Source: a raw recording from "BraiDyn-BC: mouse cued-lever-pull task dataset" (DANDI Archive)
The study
The collection pairs wide-field calcium imaging of mouse dorsal cortex with behavioural measurements over 15 training sessions, to relate cortex-wide activity to movement and to changes in behaviour during learning. Water-restricted, head-fixed mice learn to pull a lever with the right forelimb within 1 s of a tone and hold it for a water drop.

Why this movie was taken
It is one excerpt of many, not chosen for its content. Awake male VGluT1-Cre::Ai162 mouse VG1-GC#61, training day 5. GCaMP6s in excitatory neurons reports population calcium, imaged through intact skull. Left panel: blue-excited fluorescence. Right panel: blue minus violet dF/F, brighter = more active, against each pixel's 25th percentile in this clip (-4.6% to +29.6%); some blood-flow signal may remain on vessels. Olfactory bulbs at top, visual cortex at bottom, left hemisphere on left. 199 frames, 0-59.4 s, nine raw frames averaged into each (about 0.3 s), so faster events blur. Scale not recorded. Tones at 3.9, 13.6, 21.0, 32.6, 44.9 s, each followed by a successful pull; water at 4.3, 14.0, 21.5, 33.1, 45.4 s. Other pulls include 9.4, 26.4-27.7, 38.9-39.9, 50.2-50.7 s; licking accompanies many pulls.

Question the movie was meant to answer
Where and when does cortical activity change, if at all, around tones, pulls, licks and water, and between them?

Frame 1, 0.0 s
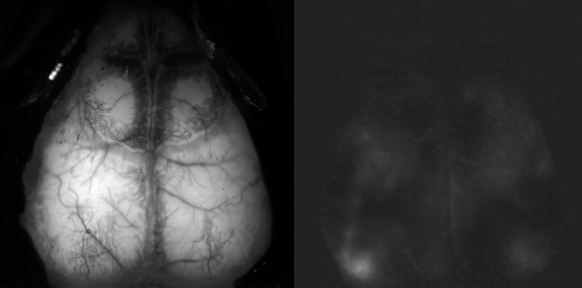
The dorsal cortex of an awake mouse is seen here through intact skull, from the olfactory bulbs and frontal motor areas back through somatosensory and retrosplenial cortex to visual cortex. Its VGluT1 excitatory neurons carry GCaMP6s: spikes open voltage-gated calcium channels, calcium binds the sensor, and each pixel pools many somata, dendrites and axons. Because the sensor decays over hundreds of milliseconds, the signal is a smoothed record of local firing. In other work, forelimb movement and licking engage motor and somatosensory areas and often spread across much of dorsal cortex, along with arousal. Here the tone, right-forelimb pull and water test how far that holds on day 5; left sensorimotor cortex, contralateral to the pulling limb, is the natural place to look for asymmetry.

About 4 s before the first tone, most of the cortex is near its quiet baseline. The exception is a focal group of active neurons in left posterolateral visual cortex, with a much weaker counterpart on the right, and a faint rise of about 2% over frontal and somatosensory cortex of both hemispheres. With no task cue yet, this is probably spontaneous or visually driven activity. The thin midline streak follows the sagittal sinus, so it is likely residual blood signal rather than firing.

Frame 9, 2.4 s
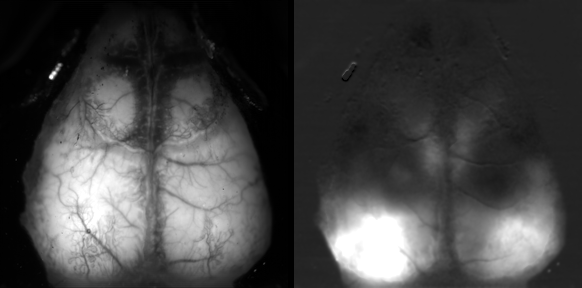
Excitatory neurons of visual cortex fire in two separate bouts, both before the first tone. The first, near 0.9 s, recruits visual areas of both hemispheres, more strongly on the left. By 1.5 s it has waned, leaving a weak, diffuse rise over much of dorsal cortex and a quiet patch within left visual cortex. The second begins on the left by 2.1 s, while right visual cortex is still near baseline, and within about 0.3 s involves both sides, with the left at the top of the display range.

Paired medial patches at the level of posterior frontal and anterior retrosplenial cortex join at 2.4 s, while lateral sensorimotor cortex stays low. This is therefore not a global arousal-like wave or a forelimb motor pattern. The left lead may reflect input from the right visual field, though spontaneous activity is possible. Sharp edges on vessels and hardware suggest slight movement, which cannot explain such broad, smooth increases.

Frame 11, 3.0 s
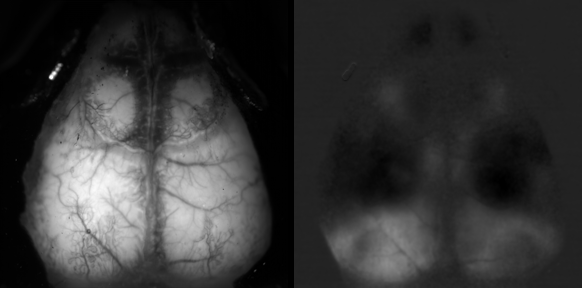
The second visual bout ends as quickly as it began. Left visual cortex drops from the top of the display range to a modest residue within 0.6 s, and the right falls with it. A fall this fast suggests that firing dropped sharply soon after 2.4 s, leaving mostly calcium clearance and sensor unbinding. In both hemispheres a patch within visual cortex dims more than its surround, as after the first bout, so visual subregions probably shut off unevenly.

As visual activity wanes, excitatory neurons in frontal motor cortex rise weakly on both sides at 2.7 s, then retreat to small lateral patches by 3.0 s. The medial patches fade too. Somatosensory cortex falls below its reference level, first on the right and then on both sides, probably through reduced firing, although imperfect blood-signal correction could contribute. The brief frontal rise could reflect visual-to-frontal communication or a small movement. With the tone still 0.9 s away and no left motor bias, it is not a cue response.

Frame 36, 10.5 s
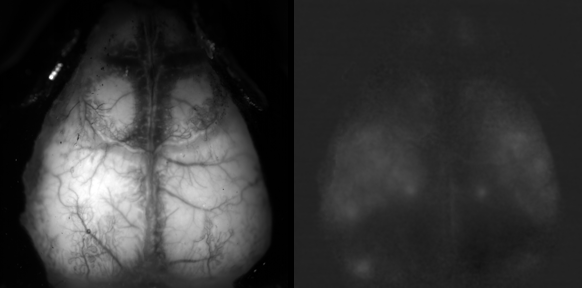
Before the first tone the somatosensory lull deepens into a cortical low: by 3.6 s lateral somatosensory areas of both hemispheres reach the bottom of the display range and visual cortex too is below reference, while the mouse is almost still. Excitatory activity then returns abruptly. Visual cortex rises in the 0.3 s that contain the tone (3.9 s), the left ahead of the right, and by 4.2 s, amid pull and water, frontal motor cortex joins in while lateral somatosensory cortex stays low. By 5.4 s visual activity has waned and a band from frontal motor into medial somatosensory cortex is raised. It outlasts the pull, which ends at 5.7 s, and fades as licking stops at 6.9 s, so continued licking and posture probably keep these neurons firing. The band begins nearly balanced, but a left lead grows as it fades, to roughly twofold in frontal and medial somatosensory cortex by 6.9 s. Because the pull is over by then, this is not simply a contralateral forelimb response. Cortex is back near or below reference by 8.1 s.

By the brief 9.4 s pull, lateral visual foci have reappeared with a left lateral somatosensory patch; by 10.5 s a weak bilateral somatosensory rise follows with little frontal activity. A longer pull, reward or licking may each explain the stronger first response, but one comparison cannot show which. Sharp midline vessel signals at 4.2 and 9.3 s probably reflect brain movement or blood, not firing.

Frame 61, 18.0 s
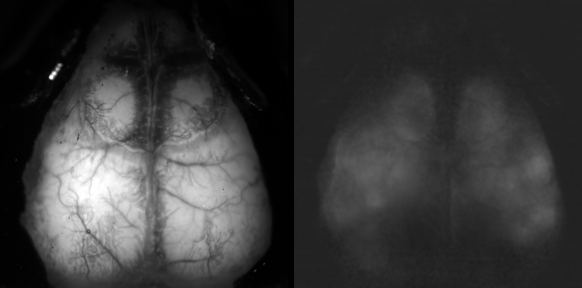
The second rewarded trial runs through the same stages as the first: visual neurons rise around the tone, frontal motor and somatosensory neurons at the pull, then a sensorimotor band alone. Beforehand, somatosensory cortex stays active through 11.7 s, with small mirror-image foci near the retrosplenial-parietal border, probably reflecting coupled homologous areas. By 12.9 s most cortex is below reference and only visual foci remain, before the tone. At 14.4 s, just after tone, pull and water, lateral frontal motor, somatosensory and visual neurons are raised on both sides, while medial frontal patches and left lateral somatosensory cortex respond least. Lateral frontal cortex is somewhat stronger on the left, medial somatosensory cortex slightly stronger on the right, so licking, posture or arousal probably contribute alongside the right-limb pull. By 15.6 s visual activity has faded, leaving a frontal-to-medial-somatosensory band, which subsides as licking ends at 15.9 s. The bright sinus again suggests movement or blood.

After a lull at 16.8 s with visual foci, somatosensory and medial frontal cortex rise together from 17.4 s to 18.0 s, without a tone, pull or water but around a brief lick contact at 17.8 s. Broad sensorimotor activation therefore does not require reward or a pull; licking or an accompanying body movement could drive it, and it starts slightly before the contact. Its medial frontal involvement distinguishes it from the trial pattern.

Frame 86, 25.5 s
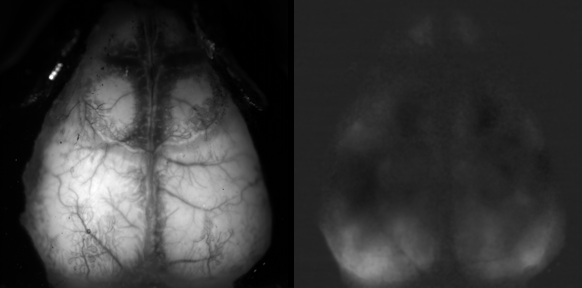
The third rewarded trial again recruits bilateral sensorimotor cortex, but here visual cortex stays quiet at the pull and fires afterward. The activation at 18.0 s collapses by 19.2 s to lateral posterior foci, stronger on the right, and small medial frontal patches, and by 20.4 s most cortex is quiet, with left visual cortex below reference. At 21.6 s, just after tone, pull and water, frontal motor and somatosensory neurons are raised while medial frontal patches respond less and visual cortex stays low. Lateral frontal cortex is the stronger on the left by 22 s, medial somatosensory cortex the stronger on the right. By 23.1 s activity is strongest in medial somatosensory cortex, probably limb or trunk territory, on both sides, and it declines only as pulling and licking end at 23.8 s, consistent with ongoing movement.

Visual cortex then switches on at 24.3 s as sensorimotor activity wanes. Its left side keeps climbing to about 20% near 24.9 s while the right holds at 6-9%, and both outlast sensorimotor cortex at 25.5 s, before the next pull and with the mouse nearly still. The visual component of the first two trials is therefore not obligatory; the sensorimotor band is the consistent part, and visual bouts may be independent. The sinus brightens faintly before the tone, suggesting movement or blood change already under way.

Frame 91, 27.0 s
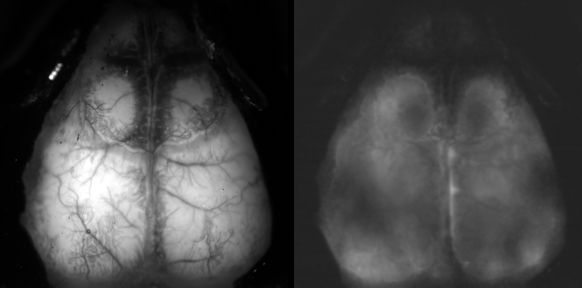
Excitatory neurons in sensorimotor cortex switch on around an uncued pull, so neither tone nor water is needed for this pattern. At 25.8-26.1 s, before the pull, visual activity spreads into medial posterior cortex as its lateral peaks fade, and paired medial posterior-frontal patches appear, stronger on the right. They could reflect movement preparation, but similar patches joined the 2.4 s visual bout with no listed pull, so visual-medial coupling is equally plausible.

At pull onset, 26.4 s, the sinus and branching vessels brighten abruptly, probably from brain movement or blood. The broader cortical rise builds more slowly: by 27.0 s lateral frontal motor and medial somatosensory neurons are raised on both sides, moderately more on the left. That bias fits the right forelimb, while the right-sided response suggests licking, posture or arousal too. Medial frontal patches again lag, as in rewarded trials, and left posterolateral somatosensory cortex stays low. Visual foci persist, so this overlaps rather than replaces the visual bout.

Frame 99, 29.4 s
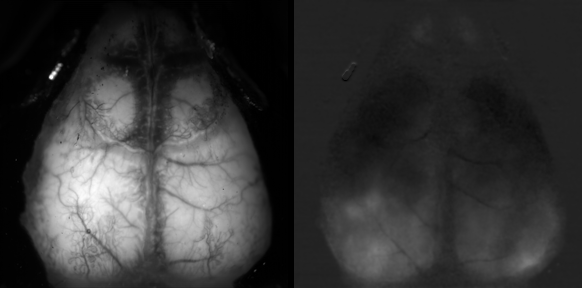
The uncued sensorimotor response ends from front to back, and posterior cortex takes over. Left lateral frontal motor neurons are strongest at 27.3 s, during the pulling period, at about 15% against 8% on the right. By 27.9 s, just after it, frontal activity has fallen by a third while medial somatosensory patches persist on both sides, the right at least as strong as the left. The left lead in lateral frontal cortex lasts to 28.2 s, as long as the licking, so it is not confined to the pull itself; the medial somatosensory component, perhaps limb feedback, licking or posture, is bilateral.

At 28.2-28.8 s visual cortex brightens on both sides, and a left focus at the border between posterolateral somatosensory and visual cortex, weakly active during the pull, climbs to about 16%, among the strongest sites in cortex, with a weaker right counterpart. It could reflect whisker input, but rising with visual cortex makes a neighbouring higher visual or parietal area at least as likely. Anterior cortex shuts down by 29.1 s and falls below reference by 29.4 s, while visual cortex and the fading left focus remain raised. Silenced firing probably explains much of the drop, but vessels have turned from bright to dark, so delayed blood-volume change may deepen it.

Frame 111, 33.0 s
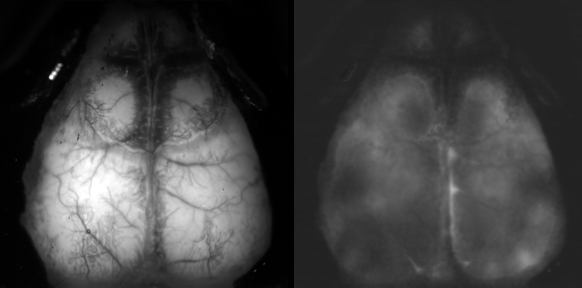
Visual cortex fires another strong bilateral bout with no cue or listed pull, then sensorimotor neurons rise before the fourth tone as the mouse starts licking. Visual activity peaks at 30.6 s, strongest on the right, while sensorimotor cortex remains low. Paired medial posterior-frontal patches join it, favouring visual-medial coupling over movement preparation as the explanation for the similar patches before 26.4 s.

The bout collapses by 31.2 s as weak activity spreads forward, more on the right. By 31.8 s medial somatosensory patches emerge and left visual cortex falls quiet behind an active band at its anterior border, perhaps a higher visual area. Lick contacts begin at 31.5 s, and frontal motor and somatosensory neurons are clearly raised by 32.1 s, so the sensorimotor rise starts before the 32.6 s tone. Licking, with the movement or reward expectation behind it, is the readiest explanation.

At 33.0 s, around the pull, the pattern strengthens only modestly, mainly in frontal cortex, and stays bilateral, with medial frontal and left lateral somatosensory cortex responding least. The abrupt sinus signal probably marks movement or blood.

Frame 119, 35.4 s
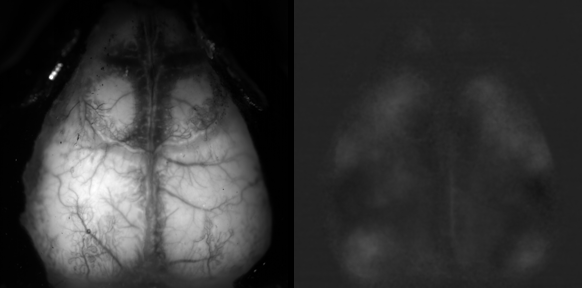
Excitatory activity during the fourth rewarded trial moves from a broad sensorimotor response into medial somatosensory cortex, then withdraws to lateral frontal and anterolateral somatosensory areas. Frontal motor neurons are strongly raised on both sides around and just after water, peaking near 33.6 s with the left ahead. By 33.9-34.2 s paired medial somatosensory patches, probably limb or trunk territory, stand out while frontal activity wanes, consistent with ongoing posture or limb feedback. The left patch outlasts the right at 34.5-34.8 s, a modest bias that fits the right forelimb, although the pull ended at 34.1 s.

Most of this activity collapses by 35.1-35.4 s, just after the last lick contact at 34.9 s. At 35.4 s a weak bilateral band remains from lateral frontal to anterolateral somatosensory cortex, probably orofacial territory, so it may be the tail of licking or tongue and jaw movement without contact. After the uncued 27 s pull, frontal cortex instead shut down before posterior areas. Lateral somatosensory cortex stays low, and the visual focus shifts from right-dominant to left-dominant. The sinus signal drops to a third by 34.2 s, as the pull ends and while cortex is still active, supporting a separate movement or blood origin.

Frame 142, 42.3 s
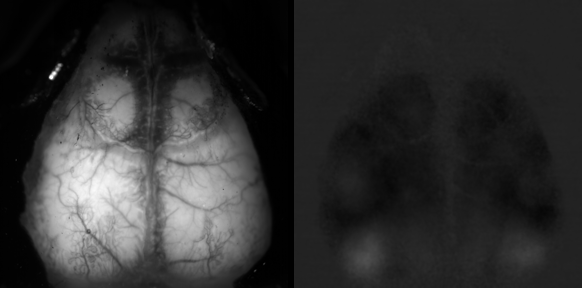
Frontal motor and lateral somatosensory neurons build up before an uncued pull, and medial somatosensory neurons follow during it, repeating the front-to-back order of the 27 s and 33 s pulls. Beforehand, sensorimotor cortex falls below reference at 36.6 s while visual foci remain active, then recovers by 37.8 s. From 38.1 s frontal cortex climbs on both sides and a right lateral somatosensory focus, perhaps facial or whisker territory, roughly doubles to about 8% by 38.7 s, as licking starts and just before the 38.9 s pull. Such a rise could be preparation, orofacial movement or both.

At 39.0 s frontal motor activity is bilateral, slightly stronger on the left, where it extends diffusely into lateral somatosensory cortex. By 39.9 s, paired medial somatosensory patches dominate, the right at least as strong, so limb feedback, posture or licking probably sustains them; they fade once licking stops at 40.5 s. Weak somatosensory activity outlasts frontal activity at 41.1 s.

Visual foci vanish by 41.1 s but return at 42.3 s, stronger on the left, as sensorimotor cortex drops below reference. This supports partly independent visual bouts; quieter firing probably causes the drop, although delayed blood-volume change could deepen it.

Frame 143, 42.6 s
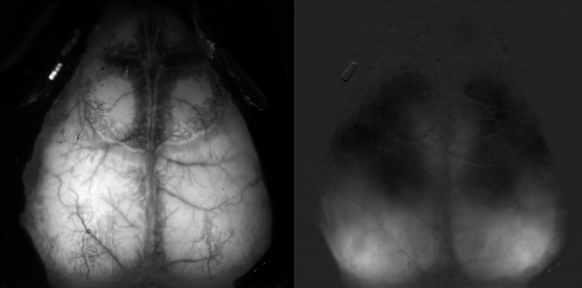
Excitatory neurons across visual cortex of both hemispheres fire together in a new bout, 2.3 s before the next tone and with no listed pull. Within one 0.3 s frame, the small lateral foci of 42.3 s grow into a broad posterior activation. It is strongest laterally, reaches medially toward retrosplenial cortex, and is nearly balanced between hemispheres despite the earlier left lead. Such rapid bilateral recruitment fits shared thalamic or visual input, or callosal coupling, though the frame averaging hides which side led.

Weak paired medial patches rise at the posterior frontal to anterior retrosplenial level, as in the 2.4 s and 30.6 s bouts, further supporting visual-medial coupling. Frontal motor and most somatosensory neurons stay below reference, so this is neither a global arousal-like wave nor the pull pattern. The mouse is at its stillest here, with the load sensor at its lowest average of the clip, so body movement is an unlikely driver; eye movement and visual input were not recorded.

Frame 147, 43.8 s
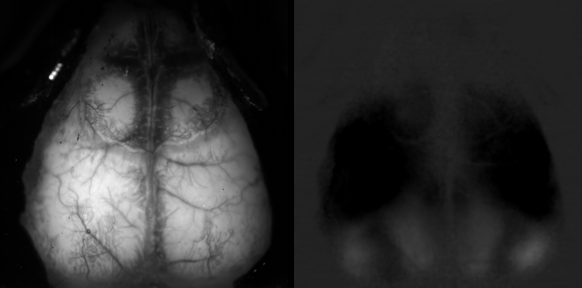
Somatosensory cortex falls into another deep lull as the visual bout ends, with the next tone still 1.1 s away, much as it did after the 2.4 s bout and slightly more widely. At 42.9 s visual activity evens out across its lateral and medial parts, while small paired foci appear in frontal motor cortex, the left slightly stronger. They persist at 43.2 s as visual cortex dims, then fade by 43.5 s. A similar frontal rise followed the 2.4 s bout, so visual-to-frontal communication gains support, perhaps through secondary motor areas that receive visual input, although a small eye or body movement remains possible.

Medial somatosensory neurons quieten first. Lateral ones briefly hold near reference, with a weak left focus at 43.2 s, before both hemispheres reach the display floor by 43.8 s. Reduced firing probably dominates, with delayed blood-volume change possibly adding to it. Visual subregions again separate: medial bands persist, a gap within visual cortex darkens, and lateral foci re-brighten by 43.8 s, more on the right. No sensorimotor rise prepares the coming pull. In a self-initiated pull task, motor cortex was suppressed from about 5 s before pulls [PMC9671502], but this pull awaits a tone, so stillness after the visual bout is the simpler reading.

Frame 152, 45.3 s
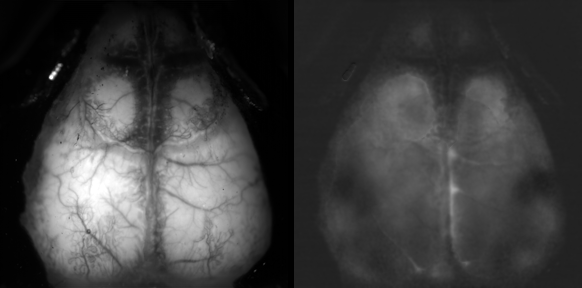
Excitatory neurons leave the deep lull before the tone, starting in medial frontal cortex and then adding lateral frontal cortex around the pull. Somatosensory cortex is still at the display floor at 44.1 s. By 44.4 s, about half a second before the tone, medial frontal motor patches appear, stronger on the left, with weaker retrosplenial activity. Recovery within 0.3 s is too fast for blood volume alone and suggests abruptly renewed firing, perhaps from arousal, anticipation or the start of licking, whose first contact comes at 44.8 s. Since visual foci are only modest here, visual coupling cannot be the sole explanation for these medial patches.

The olfactory bulbs rise weakly by 44.7 s, possibly with sniffing. By 45.0-45.3 s lateral frontal neurons strengthen past the medial patches, which hold their level on the left and rise further on the right, and activity spreads into somatosensory cortex, slightly more on the left. Medial frontal neurons, the weakest frontal responders in most earlier pulls, are thus first and well engaged in this trial. Lateral somatosensory cortex remains low on both sides. The sinus turns from dark to bright, again suggesting movement or blood.

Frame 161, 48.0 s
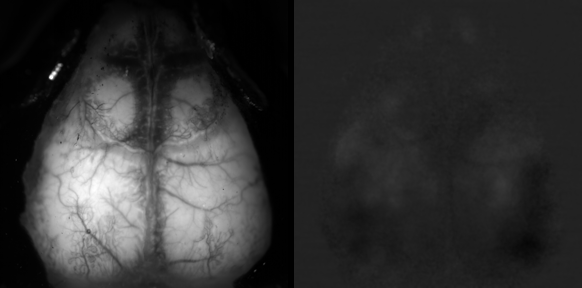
Excitatory activity in the fifth rewarded trial passes from lateral frontal motor cortex to medial somatosensory cortex on both sides, then collapses. Lateral frontal neurons strengthen around water, at 45.6 s, and a right medial somatosensory patch emerges. By 46.2 s both hemispheres have such patches, the right more sharply bounded, and by 46.8-47.1 s they outshine the waning frontal areas, with the left now at least as strong. This supports the frontal-to-somatosensory order of earlier pulls. Activity lasting about 2 s after water suggests continued firing, probably from limb feedback, posture or licking, rather than slow sensor decay alone.

Between 47.4 and 48.0 s nearly all of it disappears, leaving weak bilateral somatosensory residues. Visual cortex has no bout here; its right side sinks from about 46.8 s to deeply below reference at 48.0 s, while somatosensory neurons are still active at first. Reduced firing probably dominates, with delayed blood-volume change possible. The sinus darkens by 46.8 s, well before cortical activity ends, again separating vascular or movement signal from firing.

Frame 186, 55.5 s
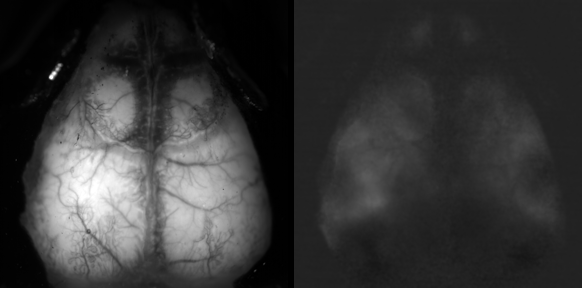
Excitatory neurons go from a cortex-wide lull into an uncued pull response, then settle into a longer, weaker state centred on lateral somatosensory cortex. At 49.2 s frontal and somatosensory areas are below reference on both sides. They rise from 49.5 s, with a first brief pull and then licking, and by 50.4 s, during the main pull, frontal motor and somatosensory neurons are raised bilaterally, slightly more on the left, while medial frontal, left lateral somatosensory and visual cortex respond least. At 50.7-51.0 s frontal activity wanes and medial somatosensory cortex dominates, clearly stronger on the left (about 10% against 6%), the side contralateral to the pulling limb. The sinus again brightens with the pull, suggesting movement or blood.

Sensorimotor activity is still present about 5 s later. By 51.6 s it has shifted to lateral somatosensory patches and a left medial one; a right lateral patch peaks at 52.5 s with a lick bout, and from 53.1 to 55.5 s a left posterolateral band bordering visual cortex is the strongest site, with a weaker right counterpart. A single brief pull and a few licks near 53.5 s renew the state only modestly. The band may include posterior barrel cortex, so whisking is plausible, and the weakly raised olfactory bulbs could reflect sniffing; a higher visual area is an alternative. Most visual cortex stays quiet, so this is not another visual bout.

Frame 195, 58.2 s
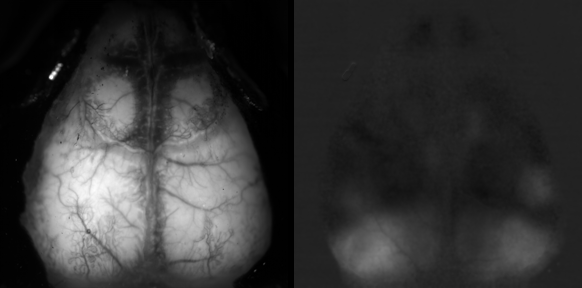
Excitatory activity switches from a sustained somatosensory state to a visual bout. Through 56.4 s, around a brief uncued pull at 55.8 s and a lick at 56.2 s, somatosensory firing spreads into frontal motor cortex and becomes more bilateral, while lateral visual cortex sinks below reference. The response is only a few percent, far weaker than after the longer pulls, and the faint sinus signal at 55.8 s marks the same movement. The state then collapses by 57.0 s, leaving weak anterolateral traces and a left medial somatosensory patch. The olfactory bulbs dim too, falling below reference by 58.2 s, consistent with whisking and sniffing stopping together, since one respiratory rhythm paces both [PMC4887653], though neither is measured here.

Visual recruitment starts with a weak right focus at 57.0 s, becomes small paired foci by 57.6 s, and is broad, bilateral and stronger on the left at 58.2 s, with no cue or pull yet. Faint medial patches accompany it, again fitting visual-medial coupling, and a right lateral somatosensory focus grows alongside, slightly behind the one active before the 39 s pull. The opposed sensorimotor and visual signals suggest alternating states, perhaps active and quiet, but earlier overlaps show this is not obligatory.

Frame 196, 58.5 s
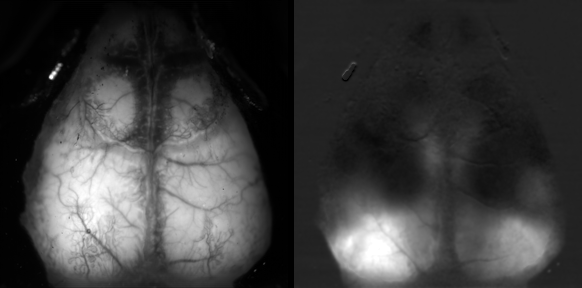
Excitatory neurons in visual cortex intensify their bout sharply on both sides within one 0.3 s frame, taking the left to the top of the display range while the right rises less. So steep a rise implies that many neurons are still firing, not a lingering sensor signal. On the left, a saturated core is flanked by smaller anteromedial and lateral hot spots, probably primary and higher visual areas recruited together, although an overlying vessel exaggerates their separation.

The faint medial patches become distinct at the posterior frontal to anterior retrosplenial level, stronger on the left like the visual response, closely resembling the 2.4 s bout and again fitting visual-medial coupling. Most somatosensory cortex stays below reference, but the right lateral focus holds its level and may belong to the bout. A brief pull is logged at 58.7 s, about the end of this frame, and sharp edges on vessels and hardware fit that small movement. It cannot have started a visual bout already broad at 58.2 s, so a visual or spontaneous origin remains likely.

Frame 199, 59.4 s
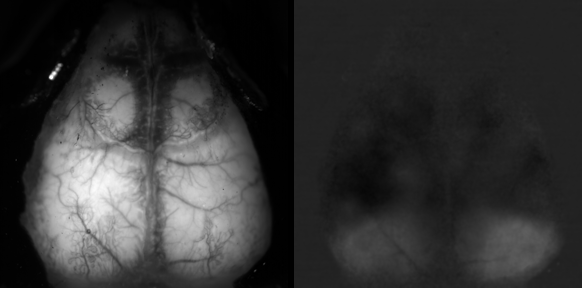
Excitatory neurons in visual cortex wind this bout down within about 0.9 s, and the two hemispheres shut off unequally. The left falls from the top of the display range at 58.5 s toward the right's level by 58.8 s, then below it by 59.1-59.4 s, when a residue remains on both sides. Left firing probably dropped abruptly after the peak, while some right-sided firing may have continued, so which side leads changes even within a bout.

The medial patches even out and reach forward into medial frontal cortex on both sides at 58.8 s, then fade by 59.1 s, closely tracking the visual decline and supporting visual-medial coupling. The right lateral somatosensory focus also peaks at 58.8 s and fades with them.

The brief, lick-free pull at 58.7 s leaves frontal motor and medial somatosensory cortex within about 1% of reference, so lever movement alone does not always evoke the broad sensorimotor pattern. Somatosensory cortex briefly nears reference at 59.1 s, before left lateral areas darken again and frontal cortex dips more mildly at 59.4 s. A lull likewise followed the 42.6 s bout; reduced firing probably dominates, with delayed blood-volume change possible.

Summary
Excitatory neurons of dorsal cortex moved between two main patterns: a sensorimotor pattern, mostly around pulls and licking, and visual bouts, mostly during stillness. GCaMP6s smooths their firing over hundreds of milliseconds.

All five rewarded pulls recruited frontal motor and somatosensory cortex on both sides, and so did the longer uncued pulls at 26.4, 38.9 and 50.2 s. In all eight, left lateral frontal activity peaked before left medial somatosensory activity, by about 0.3-1.2 s (for example 33.6 then 34.2 s, 45.9 then 47.1 s). Lateral frontal cortex was stronger on the left in all eight, most at 27.3 s (15% against 8%), whereas medial somatosensory cortex had no fixed side. The left lead fits the right forelimb, but the same mouse also shows it under anaesthesia, and its right frontal window is dimmer, so part of it is probably optical. Brief single pulls evoked little (9.4, 55.8 s) or almost nothing (58.7 s).

Visual cortex fired strong bouts near 2.4, 24.3-25.5, 30.6, 42.6 and 58.5 s, both sides taking part with a changing leader. Deep somatosensory lulls followed those at 2.4 and 42.6 s (3.3-3.9, 43.5-44.1 s), probably from reduced firing, with possible blood-volume effects. From 51.6 to 56.4 s a weaker lateral somatosensory state persisted through scattered licks and brief pulls.

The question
The movie answers this partly. Frontal motor and somatosensory neurons rise on both sides around all but the briefest pulls and subside within about 1-2 s of the last pull or lick. Averaged over 2 s, lateral frontal activity follows the body-movement sensor closely (r = 0.82). Uncued pulls show that neither tone nor water is required.

Tone, pull and water fall within about half a second, so 0.3 s frames cannot separate them. The rises before the tones at 32.6 and 44.9 s came with licking from 31.5 s and shortly before a first contact at 44.8 s, so they cannot be tone responses. In another mouse, tones without a pull or lick were followed by a small visual rise and a fall elsewhere, not by this sensorimotor rise; visual cortex also rose around the first two tones here (3.9, 13.5 s), but not the third. Licking overlaps with pulls and cannot be isolated, although the 18.0 s activation came with a lick and no pull. Between events cortex is not idle: visual bouts are as large as pull responses. One session cannot show learning.

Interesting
1. Medial patches at the posterior frontal to anterior retrosplenial level joined visual bouts (2.4, 30.6, 42.6, 58.5 s). Outside the main pull and lick periods they covaried with visual cortex (r = 0.64) but visual and lateral frontal activity did not (r = -0.12). Visual gratings drive retrosplenial and medial frontal cortex in other mice [PMC4458613], and the same pairing appears in this mouse under anaesthesia, so connections rather than movement are likely. I am fairly confident of the association, less so of its cause, since similar patches appeared at 44.4 s with modest visual activity. Test with faster imaging in darkness, eye and pupil tracking, and visual cortex silencing.

2. Lateral somatosensory cortex, probably barrel field, responded least during pulls, while a left band just behind it, bordering visual cortex, peaked between or after them: about 16% at 28.8 s beside active visual cortex, and as the strongest site at 53.1-55.5 s with visual cortex quiet. Whisking, or a parietal or higher visual area, could explain it; my confidence is low. Test with whisker video, respiration recording, and barrel and retinotopic mapping.

3. Medial somatosensory activity outlasted frontal activity on both sides, though the right limb pulls. The order recurs in this mouse on day 2. Feedback from bracing limbs or trunk is plausible; the order is fairly secure, the cause uncertain. Test with paw tracking, muscle recordings and passive limb movement.

